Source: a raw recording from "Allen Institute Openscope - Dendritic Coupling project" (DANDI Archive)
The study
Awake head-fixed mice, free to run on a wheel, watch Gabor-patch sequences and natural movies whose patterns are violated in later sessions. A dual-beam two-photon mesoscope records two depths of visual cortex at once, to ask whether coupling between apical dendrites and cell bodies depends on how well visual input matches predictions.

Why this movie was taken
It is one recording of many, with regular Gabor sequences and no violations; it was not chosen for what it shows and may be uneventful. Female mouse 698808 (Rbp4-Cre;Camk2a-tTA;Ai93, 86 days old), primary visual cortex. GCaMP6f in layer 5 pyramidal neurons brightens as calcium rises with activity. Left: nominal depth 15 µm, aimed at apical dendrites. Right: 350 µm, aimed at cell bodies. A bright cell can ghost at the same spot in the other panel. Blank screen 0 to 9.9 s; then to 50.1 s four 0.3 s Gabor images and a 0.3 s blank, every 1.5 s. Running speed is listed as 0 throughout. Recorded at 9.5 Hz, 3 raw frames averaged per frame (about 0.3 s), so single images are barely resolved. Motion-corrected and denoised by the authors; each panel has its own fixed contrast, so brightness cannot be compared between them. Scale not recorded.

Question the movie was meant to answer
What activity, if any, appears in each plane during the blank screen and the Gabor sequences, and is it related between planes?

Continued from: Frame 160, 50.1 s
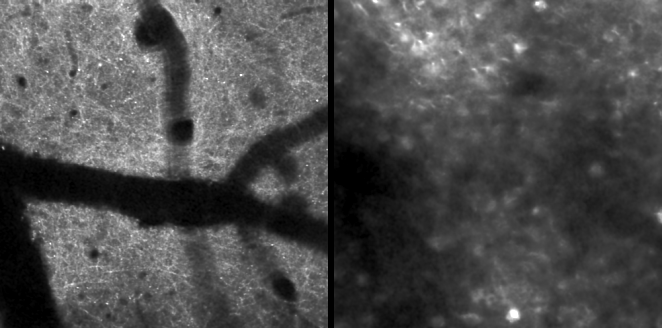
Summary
Layer 5 pyramidal neurons receive input on deep basal dendrites and on an apical tuft beneath the pia, and GCaMP6f reports calcium entering during spikes and dendritic events. During the blank screen, single somata fired sparsely (largest at 2.2 s), and isolated tuft processes lit at 8.2 to 9.8 s. Soon after Gabors began, selected tuft branches, several somata and the diffuse deep signal rose together (10.4 to 11.0 s); by 11.3 s all were falling.

Mostly staggered firing followed, broken by tuft events at 19.9 (small), 24.0 to 24.6, 29.6 to 30.6, 35.9 to 36.9 and 44.8 to 45.4 s. Each recruited discrete branches amid a mesh only a few percent brighter and cleared within about a second. Some coincided with deep flares, such as 24.6 s. Other cells fired beneath a quiet tuft: single somata at 32.2, 42.2, 44.1 and 50.1 s, and a whole corner cluster at 37.5 to 37.8 s. Somatic signals often decayed over seconds, probably reflecting slower clearance or continued firing.

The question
The movie answers partly. It clearly shows activity in both planes: sparse somatic and local tuft events during the blank, then sparse firing plus occasional multi-branch bursts during Gabors (10.7, 24.3, 29.9, 36.6, 44.8 s). No widespread tuft event appeared during the blank, but that baseline lasts only 9.9 s. The bursts occurred in a minority of about 27 sequences, 0.4 to 1.2 s after onset, so individual bursts are not shown to be visual. Weak visual drive is likelier in the population: the diffuse deep signal jumped by about a tenth in the first sequence, and after that tended to rise by about 0.5% in mid-sequence and dip by almost 1% in the blank gap.

The planes are related in part. One set of branches lit with the same deep process on three occasions (10.7, 19.9, 24.3 s) and never without it. Other pairings are looser, and strong deep events at 37.8, 42.2 and 44.1 s had no tuft match. This asymmetry fits other work on V1 layer 5, where nearly all tuft events had a somatic partner but about 40% of somatic ones did not reach the distal tuft (PMC6974354). No trunk is visible, so same-cell coupling is probable for one pair and unproven elsewhere.

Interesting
1. A tuft group and a hooked deep process repeat together. They fire at 10.7, 19.9 and 24.3 s, without overlap that could make a ghost, and always 0.8 to 1.0 s after sequence onset. They may be one neuron with a preference for a later image. Pairing: fairly sure; same cell: moderate; image preference: low. Test: trace its trunk in a z-stack and shuffle the image order.

2. One deep soma fires with and without tuft activity. It flares with nearby tuft branches at 24.6 s, and nearly as strongly at 42.2 s while those branches stay dark. Tuft recruitment may depend on spike rate or tuft input, or the first pairing was chance. Identity: fairly sure; coupling: low. Test: image both compartments faster, with cell-attached recording.

3. Tuft events come in waves of recurring groups. Different branch sets light about 0.3 to 0.7 s apart (24.0, 24.3 and 24.6; 35.9 and 36.6; 44.8, 45.1 and 45.4 s), and the 24.0 s set returns almost whole at 45.1 s. Each set may be one neuron's tuft, several being recruited during one network state. Pattern: fairly sure; cause: low. Test: sparse labelling, with pupil and field-potential recording.

